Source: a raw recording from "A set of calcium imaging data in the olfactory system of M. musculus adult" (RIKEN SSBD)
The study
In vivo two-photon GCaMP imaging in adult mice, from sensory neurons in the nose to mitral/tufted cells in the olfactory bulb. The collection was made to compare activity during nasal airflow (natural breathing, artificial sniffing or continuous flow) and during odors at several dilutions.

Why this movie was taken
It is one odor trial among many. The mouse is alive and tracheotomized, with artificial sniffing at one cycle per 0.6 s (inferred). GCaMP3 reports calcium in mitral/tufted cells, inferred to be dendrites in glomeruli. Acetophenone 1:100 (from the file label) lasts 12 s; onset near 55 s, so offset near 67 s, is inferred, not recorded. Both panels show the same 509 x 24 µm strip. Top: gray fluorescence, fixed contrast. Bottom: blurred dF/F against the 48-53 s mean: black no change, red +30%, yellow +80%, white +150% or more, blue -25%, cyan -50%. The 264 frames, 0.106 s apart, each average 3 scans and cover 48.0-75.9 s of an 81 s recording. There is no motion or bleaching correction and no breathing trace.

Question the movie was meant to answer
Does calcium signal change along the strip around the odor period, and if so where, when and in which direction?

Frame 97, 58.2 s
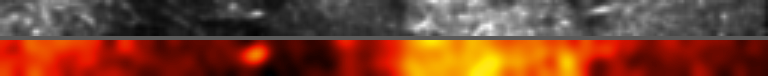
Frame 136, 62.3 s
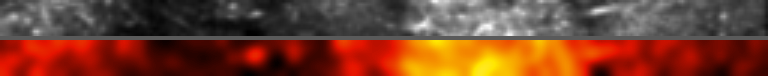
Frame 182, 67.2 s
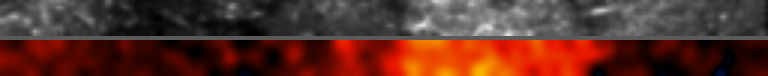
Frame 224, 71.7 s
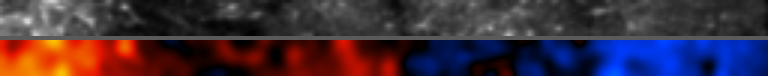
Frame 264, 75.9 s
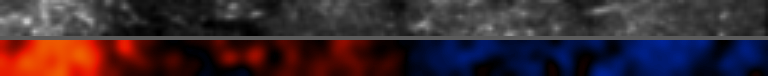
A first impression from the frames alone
One odor leaves opposite after-effects: the opposite-end tuft's sniff pulse is enlarged, while the farthest tuft goes silent and drops below its pre-odor floor. Frames and notes: after offset the opposite-end tuft swings about 32 points per sniff (18 before odor). The farthest tuft swings about 5, later 10 (14 before), and sits 17-27% below its mean, lower than its pre-odor troughs. Both tufts had been excited by the odor, so excitation alone does not predict the after-effect. Established: GCaMP can fall well below baseline only if there was ongoing calcium before. Inference: odor may reset the gain of airflow input separately for each glomerulus, upward by lingering ligand or sensitization and downward by adaptation or inhibition. A tilted focus shift could also make one end brighter and the other dimmer. It would less easily change pulse size this way, start within one sniff, or follow a glomerular border. The notes report the same signs in three other trials.

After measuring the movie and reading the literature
One odor leaves opposite after-effects in neighbouring glomeruli
In 4 of 4 trials of one odor in one field, one patch of the mouse olfactory bulb kept pulsing almost twice as strongly with each artificial sniff for at least 8 seconds after the odor, while another patch that the odor had also excited fell below its starting level and almost stopped pulsing for about 4 seconds.

What cannot be tested comes first: there is no blank trial, no second odor, no airflow trace and no structural channel, and all four movies show one field. The finding is about two tufts, A and D, in 4 of 4 trials; it is not a statement about glomeruli in general.

The strip crosses at least four glomerular tufts of mitral/tufted dendrites, all excited by acetophenone. After odor, A swings 32 points per sniff instead of 20 and keeps this for 8 s. D swings 4 instead of 15, recovering to 12, with its mean 25% below baseline and troughs below its earlier troughs. 'Silent' is right for about four seconds. Every sub-block of A rises and every sub-block of D falls in every trial (32/32 each). C is a weak D, significant for cycle range in 2 of 4 trials.

Imaging faults are unlikely. The changes are opposite in sign, follow whole tufts, begin at offset, and alter pulse and mean by different factors, unlike a focus shift. Averaging three scans trims the pulse by about 5% everywhere. Background offset changes percentages, not signs. A small focus change remains possible.

The reading as a reset of airflow gain is only partly supported. If A merely became more sensitive to airflow, its timing against C should not move. It lags C by 36-39 ms before odor, leads by about 20 ms during odor, and lies between the two after odor, with pre and post intervals apart in 4 of 4 trials. This favours odor-driven input that outlasts the valve, added to the airflow pulse (inference, about 55%). Three measurements go against it: A's pulse does not shrink while its timing drifts back toward airflow; B's new pulse after odor comes later than its odor pulse and near C's airflow timing; and C itself shifts 6-18 ms earlier just after odor. A raised airflow response therefore remains possible.

D shows a real after-depression of calcium. Whether it arises in sensory neurons or from bulbar inhibition is untested.

The nearest paper opened, PMC8059884, reports slow, glomerulus-dependent return of glutamate input after odor; PMC4585128 reports depression after prolonged odor. The 'afterimage' paper PMC3761593 and the probable source paper could not be read, and either might contain this. What remains as possibly new is the opposite change of the sniff pulse in co-excited neighbouring glomeruli. Blanks, other odors and imaging of sensory terminals would decide.

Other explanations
1. Glomerulus-specific reset of airflow gain in both directions (first reader). For: A's pulse stays up without decay; B's new pulse has airflow-like timing relative to C; D's pulse shrinks with only a small timing change. Against: A's timing relative to C changes by 30-45 ms in 4 of 4 trials, and B had almost no airflow pulse to scale, and that at another phase. About 25% as the main cause in A; in D it cannot be told from adaptation.

2. Tilted focus or movement. For: image correlation falls and no structural channel exists. Against: pulse and mean do not scale together (A x1.85 v x1.45; D x0.3 v x0.64), timing changes, whole tufts change together (32/32 blocks), locked to offset in 4 of 4 trials. About 3%.

3. Bleaching, laser or detector drift. Against: opposite signs at once; F0 similar across trials (A 49-53, D 51-54). About 1%. The mean of D was already falling before odor in trial 9 (-2.4 to -3%), small against -22%.

4. Slow indicator decay. Against: fresh full-size pulses in A at each sniff. About 2% for A.

5. Airflow change at valve closing. No flow trace or blank. A common flow change would need opposite glomerular sensitivities. About 10%.

6. Lateral inhibition of D by still-active A/B, as the mechanism of (2). Possible, not separable here.

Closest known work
Nearest opened: PMC8059884 (2021), passages: glutamate input to M/T dendrites includes prolonged increases that return slowly after offset and differ among glomeruli, and M/T suppression is nearly always accompanied by glutamate suppression. Same: glomerular diversity and slow return. Differs: short odor, and no opposite change of the airflow pulse after odor in the passages read. What is left as new is that narrow point: opposite changes of the sniff pulse in co-excited glomeruli of one field.

- PMC4585128 (2015), opened, passages: 30 s of odor lowers later glomerular M/T odor responses for minutes, attributed to reduced peripheral input. Differs: test odor pulses, no airflow pulse, no enhanced glomeruli in the passages read.
- PMC7378796 (2020), opened, passages: sniff-locking in clean air, and phase advance of excited putative mitral cells during odor. Nothing found on post-odor pulses.
- PMC3578271 (2013), opened, passages: OFF and inhibited juxtaglomerular cells. Differs in cell type.
- PMC3761593 (Patterson, Lagier and Carleton 2013, 'odor afterimage'): not open, title only. It could already contain part of this.
- Matsumoto et al. 2009, 'Odor-induced persistent discharge of mitral cells': title only, cited in a check.
- PMC5719977 (opened, only references matched) and PMC8474650 (opened, no match): no bearing found.

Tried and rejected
Could not be run: blank, other odor, flow trace, structural channel, terminals, other fields. Rejected as causes: repeated frames, saturation, lateral drift, common brightness change; change of sniff rate (1.665-1.67 Hz before, 1.66 Hz after); spread of signal from the gap (signs survive its subtraction). Focus shift: very unlikely, not strictly excluded. Pure scaling of A's airflow pulse: does not fit the A-to-C lag. B's timing, which I first counted for lingering odor, does not support it and was withdrawn.
Projection and excerpt: each frame is the mean of 3 scans, which lowers a 1.67 Hz pulse by about 5% equally in every tuft and epoch, so it cannot make opposite changes. The undisclosed offset and the fixed contrast alter percentages (D mean -25% in colour, -36% in gray), not signs; the dF/F baseline is only 48-53 s. The clip ends at 75.9 of 81 s, so A's full recovery is not seen; pre-odor pulses were similar in all four trials.

